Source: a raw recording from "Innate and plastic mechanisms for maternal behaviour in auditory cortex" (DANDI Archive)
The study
The authors image calcium in excitatory or inhibitory neurons of the auditory cortex of female mice (mothers, and virgins before and during co-housing with a mother and litter) while playing pure tones, pup distress calls, or calls morphed to be faster or slower. They ask how much cortical sensitivity to pup calls is innate and how experience with pups and oxytocin shape it.

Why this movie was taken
It is one of many recordings following the same animals across co-housing (naive, first retrieval, 24 h and 48 h later), with retrieval tested every 12 h. This C57BL/6 virgin was imaged 48 h after she first retrieved pups, while calls with changed intervals between syllables were played; sound times are not stored. In vivo two-photon imaging, one grey panel: a calcium indicator (type not recorded) in excitatory neurons; a cell brightens as calcium rises with firing. About 0.26 s per frame, 58.6 s, raw frames 581-814 of 820, so an excerpt. A running mean of 5 frames (1.3 s) and slight spatial smoothing blur brief events; flickering grain is photon noise. No motion or bleaching correction; contrast fixed; scale not recorded; the picture may be rotated or mirrored. Not chosen for its content, so it may be uneventful.

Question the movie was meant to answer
Which excitatory cells, if any, change in brightness while morphed pup calls are played, when, and for how long?

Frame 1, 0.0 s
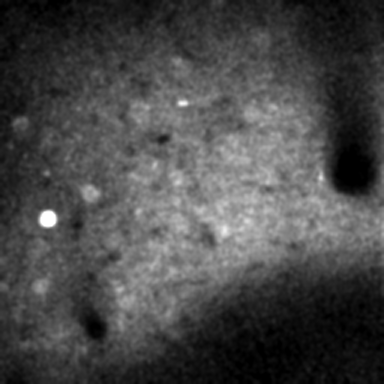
The excitatory neurons of this virgin's auditory cortex lie in a dense mesh of their own dendrites and axons, and here that neuropil supplies most of the light, as a diffuse haze in which only a few cell bodies stand out. When such a neuron fires, voltage-gated channels admit calcium, the indicator binds it and the soma brightens; pumps and exchangers then clear the calcium, so in other cortical recordings a burst leaves a transient lasting about a second or more. Blood vessels exclude the indicator and absorb light, which probably explains the small dark gaps and the broad shadows beside and below the tissue.

The experiment asks whether cells that hear pup calls still respond when the intervals between syllables are changed, two days after this female began retrieving.

At this moment the population looks quiet or only weakly active: a few somata are modestly brighter than the neuropil, and no group is lit together. One round soma is saturated. It could be firing strongly, or it could express much indicator or hold chronically high calcium; because it is clipped, its even filling cannot show whether the nucleus is really bright. A single frame gives no baseline, so only later change can separate resting brightness from activity.

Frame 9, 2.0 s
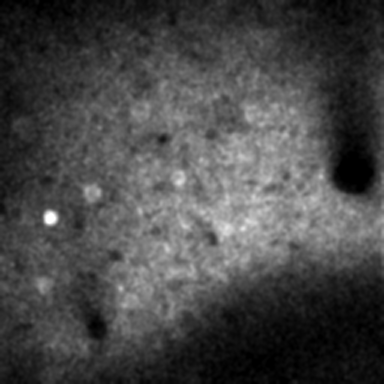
The cortex itself appears to have shifted under the objective, so most of the brightness changes here probably do not report firing. Over 2 s the tissue slides slightly sideways, by a small fraction of a cell diameter, and in the first second its fine dark vessels also gain contrast. The saturated cell narrows, a faint soma near the edge fades, small bright profiles disappear, and a soma in mid-field sharpens into a ring with a thin process briefly visible below it. Calcium does not move cells; a small rise or fall of soft brain tissue, probably from a postural or breathing movement, does, because it slides each cell through a thin optical section.

The mid-field ring could include some calcium entry, but it sharpens just as other structures drop out, so it is not clear evidence of a response. Its dark centre fits an indicator largely excluded from the nucleus, as in healthy neurons. The saturated cell stays clipped, so neither its filling nor a modest fall in its calcium can be judged. No group of cells brightens together.

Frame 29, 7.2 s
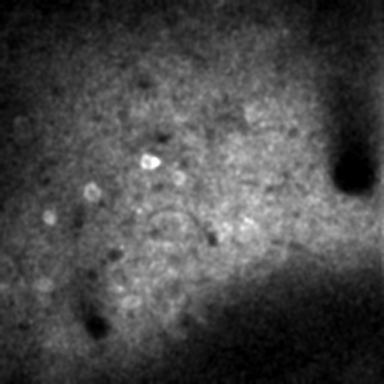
Two excitatory neurons seem to change activity in sequence, one calming as another starts. The saturated cell stays clipped until about 3.8 s, then dims steadily to a modest soma by 7.2 s. A fall over roughly 3 s suits calcium being pumped out after a burst, whose peak clipping had hidden.

A mid-field cell, indistinguishable from neuropil at 5.4 s, appears as a faint ring near 5.9 s, brightens by 6.4 s and nears saturation by 7.2 s around a dark nucleus. Its brightest part lies to one side, perhaps a proximal dendrite or a second, touching cell. Nearby somata barely change, which favours calcium entry during firing.

A crescent-shaped soma also rises modestly near 5 s and then weakens, possibly a smaller bout. The tissue has settled after its first sideways slide: the dark gaps and ringed somata keep their places and contrast while these cells change, so refocusing is an unlikely cause of either large change. A curved dark line, probably a capillary, merely stands out more as the neuropil around it brightens. Without sound times, neither bout can be tied to a call.

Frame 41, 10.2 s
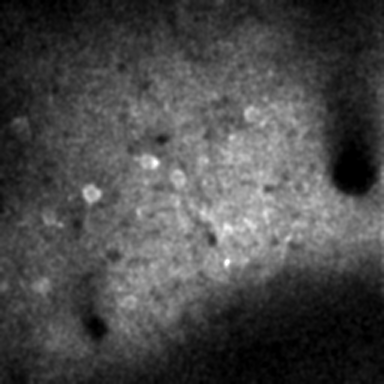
The mid-field excitatory neuron completes what looks like one burst. It is clipped from about 7.7 to 8.7 s, then dims through 10.2 s but stays above the neuropil, so the transient has lasted about 4 s since its rise. Firing probably outpaced calcium clearance, then slowed and let pumps and exchangers catch up. Its two halves now part: the ringed soma fades while the lobe beside it stays bright, which favours a second, touching cell or a dendrite over one uniform soma.

A much smaller profile near the shadow's edge appears abruptly at 8.2 s, stays near its peak from about 8.7 to 9.5 s and then weakens, so a piece of dendrite or axon has probably filled with calcium.

One of the steadily ringed somata joins late. It keeps its level until about 9.5 s, then gains nearly half its contrast above the neuropil within a second, with a thin process below it. The vessels and the other ringed soma hardly change, so a short bout of firing is likelier than refocusing. No wider group joins in.

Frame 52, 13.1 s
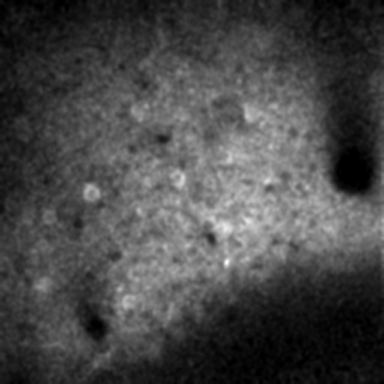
The mid-field excitatory neuron finishes its calcium transient and falls silent, or nearly so. Its bright lobe drops quickly to 11.3 s, a faint ring around a dark nucleus remains at 11.8 to 12.0 s, and by 12.5 s the cell merges with the neuropil. Rise to baseline thus took about 6 s, long for a single brief burst, so the cell probably fired repeatedly before pumps and exchangers cleared the calcium, unless the indicator itself is slow. Soma and lobe decline over the same seconds, so they could still be one cell, and my preference for two structures is weaker.

The ringed soma that brightened late peaks near 10.5 s and returns toward its usual level by about 12 s, a fast rise and slower fall that fit a brief bout of firing. The small profile near the shadow fades to about a third of its peak and then climbs again from about 12.3 to 13.1 s at the same spot. A second calcium transient in that process is likely, because nearby vessels and somata are unchanged. Another small profile lights from about 11.8 to 12.5 s, though averaging could stretch one bright frame that far. No new soma clearly fires.

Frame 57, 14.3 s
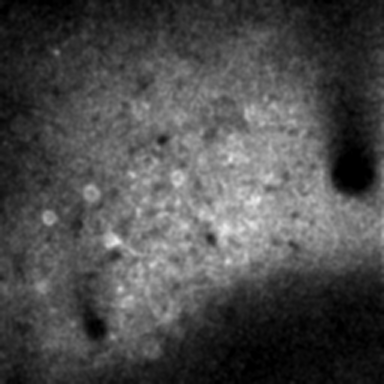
Two excitatory neurons start firing almost together at the end of this interval, while the surrounding neuropil brightens too. Beside a small dark gap, likely a vessel, a soma is lost in neuropil until 13.8 s, faint at 14.1 s and bright at 14.3 s, together with a thin process, probably a proximal dendrite. Such a step despite averaging implies an abrupt onset, and spikes spreading back into a dendrite would admit calcium in both compartments.

The second is the neuron that was saturated when the excerpt began. It had decayed to a dim disc and now brightens in place from about 13.6 s to an evenly lit soma by 14.3 s. Its return shows a healthy cell that fires in bouts.

The haze across the whole tissue also rises by several percent in the same half second. In visual cortex, neuropil changes of this kind report many axons and dendrites together and can be coherent over wide areas (PMC5519560), so a shared input, possibly a call, probably reached the network although few somata answered visibly. Vessels and the ringed soma nearby hold their shape, which argues against refocusing. Persistence and decay will test this.

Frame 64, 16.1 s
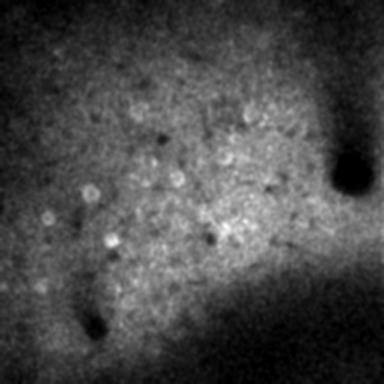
The neuron beside the dark gap passes much of the test I set, because its soma stays bright while the vessels and ringed cells around it keep their form. It climbs to near clipping by 14.8 to 15.4 s, then dims slightly but remains well above the neuropil at 16.1 s. A rise of about a second followed by a slower fall suits calcium entering during firing, with pumps and exchangers now beginning to clear it, though the decay is not finished.

Its thin process is clear until about 15 s but gone by 15.4 s, while the soma is still bright. A thin dendrite has more membrane for its volume, and in visual cortex dendritic calcium signals do rise and fall faster than somatic ones (PMC6974354), so faster clearance is the simplest reading.

The neuron near the tissue edge, rising in step with it, peaks at 14.8 s and has lost about half of its increase by 16 s, also as a calcium transient would. The neuropil peaks at 14.8 s and is nearly back by 16.1 s. The network event was therefore short, and only two somata clearly outlast it.

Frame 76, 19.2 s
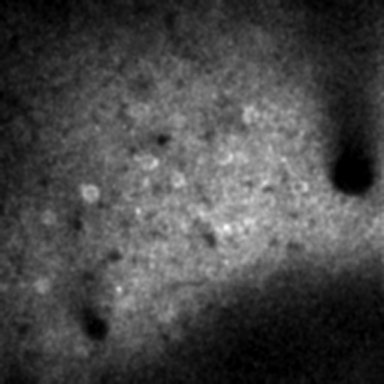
The neuron beside the dark gap ends its response: its soma drops sharply by 16.6 s and merges with the neuropil by about 17.2 to 17.7 s. Rise and decay together lasted just over 3 s, which fits a shorter bout of firing than the mid-field cell's 6 s. The neighbouring gap keeps its shape, supporting calcium clearance, and the neuron near the tissue edge is also sinking back.

The mid-field neuron that burst near 8 s now fires again, more weakly. It emerges at the same place as the same lopsided ring from 16.6 s, its side lobe brightest, reaches a maximum near 17.9 s and then declines, remaining above the neuropil at 19.2 s. Its dark nucleus and lobe look as before, so they probably belong to one neuron. A crescent-shaped soma nearby peaks around 17 s and partly fades. The two overlap closely enough to suggest a common input, although one overlap cannot show it. Fine processes also come and go, but the vessels stay put, so local calcium entry is at least as likely as movement. No broad group joins in.

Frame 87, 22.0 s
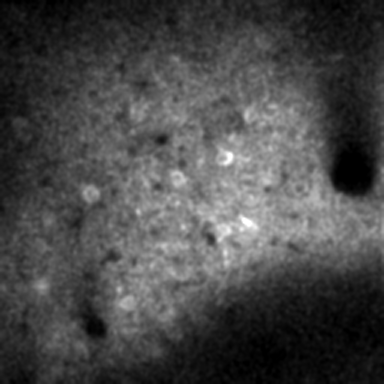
A small excitatory structure probably fires abruptly in this interval. An elongated profile that is barely above the neuropil at 20.2 s is bright by 20.5 s, near clipping by 21.0 s, and still bright at 22.0 s. That outlasts what averaging could make of a single bright frame, so calcium probably stays high through continued spiking or slow clearance. Its narrow shape suggests a thick dendrite or the edge of a soma.

Beside it, next to a dark gap, a soma brightens more weakly from about 20.5 s, and a thin process appears below it by 22.0 s. The two could share an input or belong to one cell.

The crescent-shaped soma farther off, the same one that peaked near 17 s, brightens by 20.2 s, dips slightly near 21.0 s and is brightest at 22.0 s, which fits renewed firing. Meanwhile the mid-field neuron's second bout fades gradually over these seconds as its calcium is cleared. Vessels and steadily ringed somata stay the same, so a depth shift is not needed to explain these changes. Most cells stay quiet.

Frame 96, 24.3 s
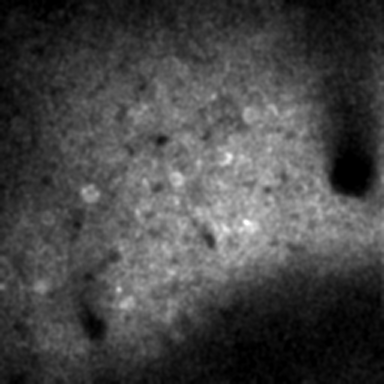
The elongated structure and the crescent-shaped soma are probably both easing from their bouts of activity, though neither has finished. The elongated one stays at or near clipping until about 23.0 s, then shrinks and dims, though its core is still bright at 24.3 s. Its elevation has therefore lasted about 4 s, which suits sustained spiking followed by calcium clearance. The crescent holds until about 23 s and then loses only about a fifth of its brightness above the surroundings, so it remains clearly raised. The two may share the timing of an input, but one overlap does not show that.

The soma beside the dark gap weakens too, and the process below it vanishes by 23.0 s, ahead of most of the somatic decline, as expected if a thin dendrite clears calcium faster. The tissue slips slightly sideways in the last second, which could alter faint outlines such as the broad process that surfaces in mid-field by 24.1 s. A ringed soma away from these cells stays about as bright, so the decline is not tissue-wide. No new cell clearly fires.

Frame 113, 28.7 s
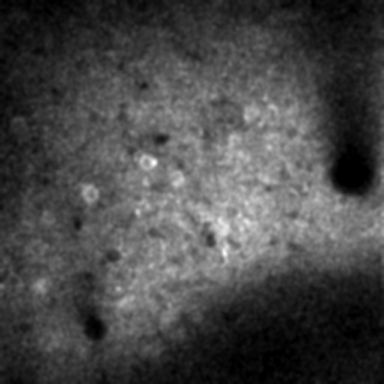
The mid-field neuron fires again as the earlier bouts end. Its soma cannot be told from the neuropil at 25.9 s, appears by 26.6 s and is a bright ring around a dark nucleus by 27.1 s, in the same place and with the same bright side lobe as in its bouts near 8 and 18 s. It dips slightly near 27.9 s and is bright again at 28.7 s, so calcium has stayed high for at least 2 s, as repeated spiking would produce. A nearby soma and dark gap change little, which favours calcium entry over a cell body moving into focus. This is at least its third bout, so one neuron supplies several of the transients seen here.

The crescent-shaped soma stays raised to about 25.5 s and then falls quickly, merging with the neuropil by about 26.6 s after roughly 6 s of elevation. The elongated structure is lost by about 26 s, consistent with calcium clearance. The process below the soma beside the dark gap brightens again by 28.7 s, probably another brief calcium entry, because the vessels beside it are unchanged. No wider group joins in.

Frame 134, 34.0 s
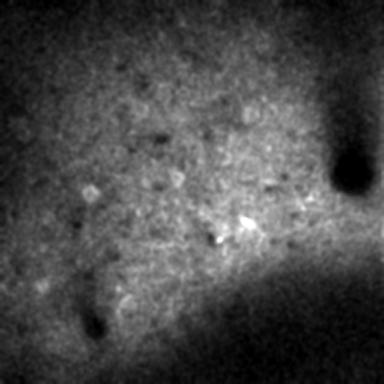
The elongated structure near the dark gap probably fires again after a quiet spell. Only a faint patch lies there through 33.3 s, yet by 34.0 s it is near clipping, at what looks like the site active from about 20.5 s. A small profile against the gap and a pair of fine profiles nearer the large shadow brighten in the same step, so a shared input may have driven several cells or dendrites, or some of these may be dendrites of one cell. Nearby somata, gaps and vessels change little, which argues against a sudden depth shift. Persistence and decay will help decide.

Before that, the mid-field neuron's latest bout, which began near 26.4 s, loses most of its signal by 29.7 s and merges with the neuropil by about 30.5 s, while its neighbour stays bright. That favours calcium clearance after roughly 3 to 4 s of elevation. The process below the soma beside the gap vanishes again by 29.7 s. A small soma near the persistent ringed cell rises between about 30 and 32 s and is nearly gone by 33.5 s, in the form of a single weak bout; the crescent-shaped soma shows a small rise over the same seconds.

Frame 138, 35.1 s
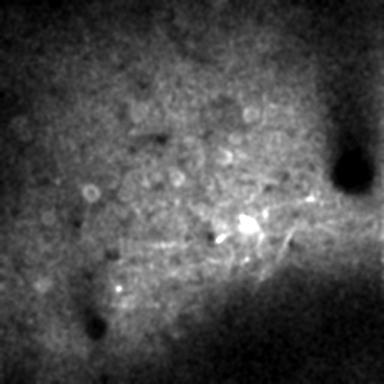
The elongated structure now looks like part of a whole excitatory neuron in strong activity, with calcium high in both its soma and a process. Through 34.6 s its clipped area widens from a sliver to a broad, filled body, and a short process, probably a proximal dendrite, strengthens beside it. The profile against the dark gap stays bright and lengthens into a rod, so both pass the persistence test so far. Sustained firing with calcium entry is likely, but clipping hides whether calcium is still rising.

Several other fine processes join within about a second, in steps: a horizontal one near 34.0 s, then an oblique one beside the large shadow and a round profile near the tissue's lower border by 35.1 s. The neuropil around them also rises by a few percent, much less so farther away. Because the vessels and ringed somata hold their position and contrast, these are more likely dendrites and axons filling with calcium than tissue coming into focus. A shared input, or dendrites of the active cell, could explain them. A crescent-shaped soma brightens too; most somata remain dim.

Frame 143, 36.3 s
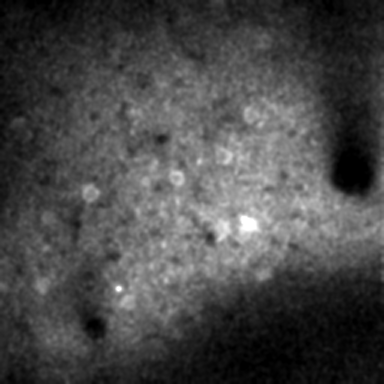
The strongly active neuron keeps its calcium high while the processes around it go dark, so a brief wider activation outlasts itself in one soma. That soma is still clipped at 36.3 s, over 2 s after it lit up, although its saturated area has shrunk somewhat. Repeated spiking or slow clearance could sustain this.

The oblique and horizontal processes, the short process beside the soma and the rod against the dark gap all fade, mostly by 36.1 to 36.3 s, each having been bright for about 1.5 to 2 s. Thin dendrites clear calcium faster than somata in other cortical recordings (PMC6974354), and these did not all start at the same instant. Vessels and ringed somata stay as they were, so loss of focus is the weaker explanation, though averaging could hide a momentary jolt.

A round profile near the tissue's lower border, much smaller than a soma, lit at about 35.0 s, peaks near 35.8 s and is starting to dim. It may be a dendrite cut crosswise. The crescent-shaped soma also passes its peak and dims. No new soma clearly fires.

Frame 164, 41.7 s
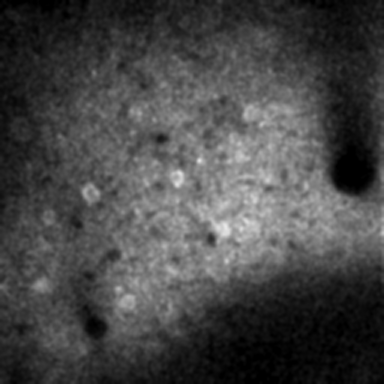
The strongly active neuron ends its bout as a fine dendrite elsewhere probably starts one. The neuron's clipped area shrinks through 37.4 and 38.1 s, a dim remnant remains at 39.9 s, and by 41.0 to 41.7 s only a faint, ring-like outline is left. It was elevated for about 6 s from 34 s, so firing probably slowed near 36 to 37 s and calcium was then cleared.

A round profile much smaller than a soma, faint at 37.4 s, is bright by 38.1 s, clipped at 38.9 and 39.9 s, and nearly gone by 41.7 s. It stays in place while the ringed soma beside it barely changes, favouring calcium entry over refocusing. It may be an apical dendrite cut crosswise, its soma lying deeper. The similar profile near the tissue's lower border fades from 36.3 to about 39 s.

The crescent-shaped soma brightens again until about 38.5 s and is lost by 39.5 s, and the mid-field neuron rises weakly from about 38 to 40.5 s. These small bouts overlap the dendrite's, while the vessels remain unchanged, so weak firing is the likelier cause.

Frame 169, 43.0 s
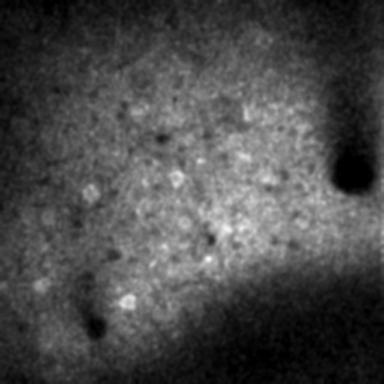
Two excitatory structures probably begin firing together at the very end of this interval. A soma near the tissue's lower border stays modest and evenly filled through 42.7 s, then brightens sharply by 43.0 s. In the same step a profile much smaller than a soma, below the dark gap and only faint at 42.7 s, becomes bright, perhaps a dendrite cut crosswise. Abrupt calcium entry fits, because the gap and the somata around them barely change in that step. A shared input, possibly a call, could drive both, and the neuropil across the tissue starts to brighten over the same half second, as it would if many fine processes were engaged. One bright frame could also give such a step, so persistence is again the test.

Before that the population is at its quietest: the strongly active neuron and the crescent-shaped soma have sunk into the neuropil, and the overall haze is low from about 41 to 42 s. A faint round soma surfaces in mid-field, too weakly to call firing. Most cells remain quiet.

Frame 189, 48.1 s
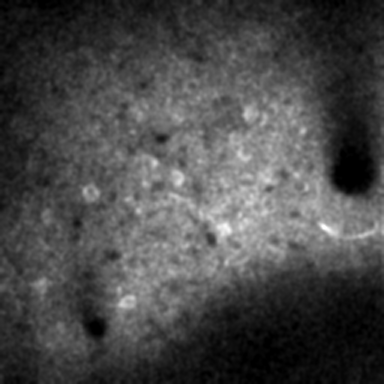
The soma near the tissue's lower border passes the persistence test, so it probably fired in a sustained bout. It is clipped around a dark nucleus by 43.8 s, dips a little near 44.7 s, recovers to a second maximum at about 45.6 s, then dims from 46.3 s to a modest ring by 48.1 s. An elevation of 4 to 5 s with two maxima suits at least two volleys of spikes, then calcium clearance as firing slowed. The small profile below the dark gap peaks with it at 43.8 s but is down to about half by 45.0 s and nearly gone by 46 s, without a second rise. The shared onset allows a common input; the shorter signal fits a thin dendrite's faster clearance or a briefer response. The neuropil peaks with the onset, a few percent up, and declines by 46 s.

Late on, a long curved process beside the large shadow, faint at 47.4 s, becomes bright by 48.1 s, most strongly along one segment, and another thin process appears in mid-field. Both probably fill with calcium, since the vessel pattern stays the same. Most somata remain quiet.

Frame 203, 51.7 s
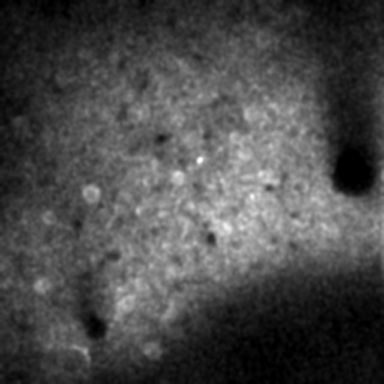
A fine neuronal process probably fills with calcium during this interval, while most excitatory somata stay quiet. A round profile much smaller than a soma is only a faint speck at 49.4 s, clipped by 49.9 s, still clipped at 51.2 s and smaller by 51.7 s. The ringed soma beside it barely brightens, so calcium entry is likelier than refocusing. About 2 s of elevation suits a short bout of spikes, perhaps in an apical dendrite cut crosswise. It lies exactly where a profile was active near 38 to 41 s, so the same process has almost certainly fired twice.

The mid-field neuron also has another bout: its lopsided soma, brightest along one side, rises to a peak near 49.4 s and is back near the neuropil by about 51 s. Its bout just precedes the fine process's, which leaves open a common drive.

The long curved process holds until 48.6 s, then fades to nothing by about 51.2 s, whereas the mid-field process is gone by 49.4 s. These different time courses favour separate calcium clearance in each over one loss of focus. A new process surfaces near the lower border late on.

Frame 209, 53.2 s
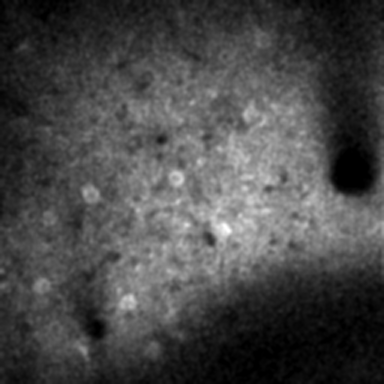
The fine process that filled with calcium near 49.9 s is probably clearing it, while the soma next to the dark gap may be starting to fire. The process was already shrinking before 51.7 s and dims steadily to a faint speck by 53.0 to 53.2 s, so its elevation lasted about 3 s, as a short bout followed by calcium extrusion would.

A slight movement of the tissue may overlap the later part of that fall. Around 52.5 s a second small profile is lost, a pair of fine ones appears, and the neighbouring soma turns from a filled disc into a ring around its dark nucleus, but the vessels change little. The soma near the lower border also regains its ring, as the curved process close to it fades.

The soma next to the gap brightens gradually from about 52.2 s to near clipping at 53.2 s. The neuropil across the tissue is also a few percent brighter during this interval, so part of that rise may be shared with surrounding fibres and not the soma's own firing. Persistence and decay must decide. No wider group of somata joins in.

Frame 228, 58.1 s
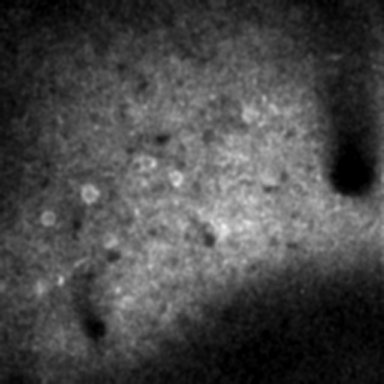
The soma next to the dark gap fails most of the persistence test: it falls from near clipping at 53.2 s to a modest patch by 54.0 s and is nearly lost in neuropil by 56.6 s. The neuropil falls as abruptly over the same second and the tissue slips slightly sideways, so a brief shared activation or movement fits at least as well as its own spikes.

Another excitatory neuron probably fires briefly. Two short bars, already faintly visible at 53.2 s, brighten by 54.0 s, near clipping around a dark centre at 54.8 s, then are faint at 55.8 s and gone by 56.6 s. They could be opposite rims of one soma, with calcium rising and clearing in about 2 s. An oblique process near the large lower shadow comes and goes with them, perhaps under a common input.

Late on, three neurons active earlier brighten weakly together: the mid-field neuron returns as a ring from about 56 s, and the edge neuron and the soma beside the left-hand small gap, which had fired together at 14 s, both rise from about 57 s. A thin process with a bright spot lights at the same time. Repetition of the pair hints that they share inputs. The two steadily ringed somata remain visible throughout.

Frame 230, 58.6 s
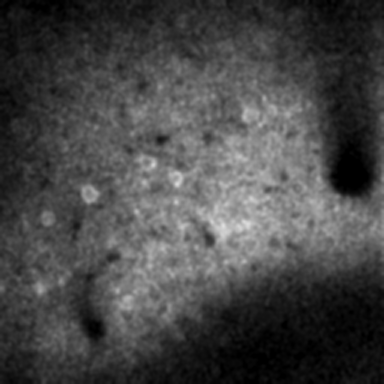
The excitatory population ends the excerpt nearly quiet, with one last weak joint activation subsiding. The thin process and its bright spot, which had appeared by 58.1 s, fade together by 58.4 s and are almost gone at 58.6 s. The soma next to a small dark gap and the neuron near the tissue edge, which rose with it, both lose part of their recent gain over the same half second, while the mid-field neuron's faint ring holds. Calcium clearance, fastest in the thin process, explains this as well as any movement, because the vessels and the two persistently ringed somata keep their form; half a second is too short to be sure.

Over the excerpt, a few single neurons or processes fired at different times, several of them more than once, with calcium raised for about 2 to 6 s. No large group of somata lit up together, but the neuropil rose briefly by several percent on a few occasions, most clearly at 14 s when two neurons fired. Without sound times, none of these bouts can be assigned to a morphed call or separated from spontaneous firing.

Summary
Excitatory neurons in auditory cortex admit calcium when they spike. The indicator brightens their somata and sometimes their dendrites until pumps and exchangers clear it. Over 58.6 s most somata stayed dim in the neuropil, while a few fired in bouts, several of them repeatedly. A neuron near the tissue edge, clipped from the start, decayed after 3.8 s and fired again at 14 s. A mid-field neuron was raised from about 6 to 12.5 s and again, more weakly, at about 16.6 to 21, 26.4 to 30 and 48 to 50.5 s. A soma beside a dark gap fired from 14.1 to 17.5 s, together with the edge neuron. An elongated structure, probably a neuron, was raised from 20.5 to about 25.5 s and from 34 to about 40 s, a crescent-shaped soma several times before 40 s, and a soma near the lower border from 43 to 48 s. Fine processes also lit, many together at 34 to 36 s. The tissue slid sideways at the start and slipped slightly later, but vessels and ringed somata kept their form, so depth movement explains little after the first second or two. No large group of somata brightened together.

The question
The movie answers this partly. At least six excitatory neurons changed in ways that suit firing, each raised for about 3 to 6 s per bout: the edge neuron (0 to 7 s, then 14 to 16 s), the mid-field neuron (clipped 7.7 to 8.7 s), the soma beside the gap (near clipping 14.8 to 15.4 s), the elongated neuron (34 to 36 s), the crescent-shaped soma (20 to 25.5 s) and the lower-border soma (43.0 to 45.6 s). A steadily ringed soma (9.7 to 12 s) and one or two others fired weakly and briefly. Clipping and averaging blur onsets, peaks and durations. Without sound times, the movie cannot show whether morphed calls drove any bout, nor any effect of altered intervals or pup experience.

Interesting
1. The same few cells returned: the mid-field neuron had at least four bouts, and the edge and gap-side neurons rose together at 14 s and again weakly at 57 s. This could reflect repeated sounds, shared input or spontaneous firing; elsewhere in auditory cortex sound responses are sparse (PMC2214813). I am confident of the identities, less of any shared input. Repeating calls and silent trials with sound times would separate these.

2. A round profile much smaller than a soma lit at about 38 to 41 s and at 49.7 to 53 s at the same spot, while the ringed soma beside it changed little. It may be an apical dendrite of a deeper neuron. I am confident of the signal, less of its identity. Imaging a depth stack, then soma and dendrite together, would test this.

3. The neuropil brightened briefly by about 4 to 7 percent, most clearly at 14 to 16 s across the whole tissue as two neurons fired, and again near 43 to 45 s and 51 to 53.5 s. Many axons and dendrites may have been driven together, by sound or by arousal, while few somata answered. I am moderately sure it is neural. Sound times, films of the body and pupil, and a calcium-insensitive second fluorophore would test it.

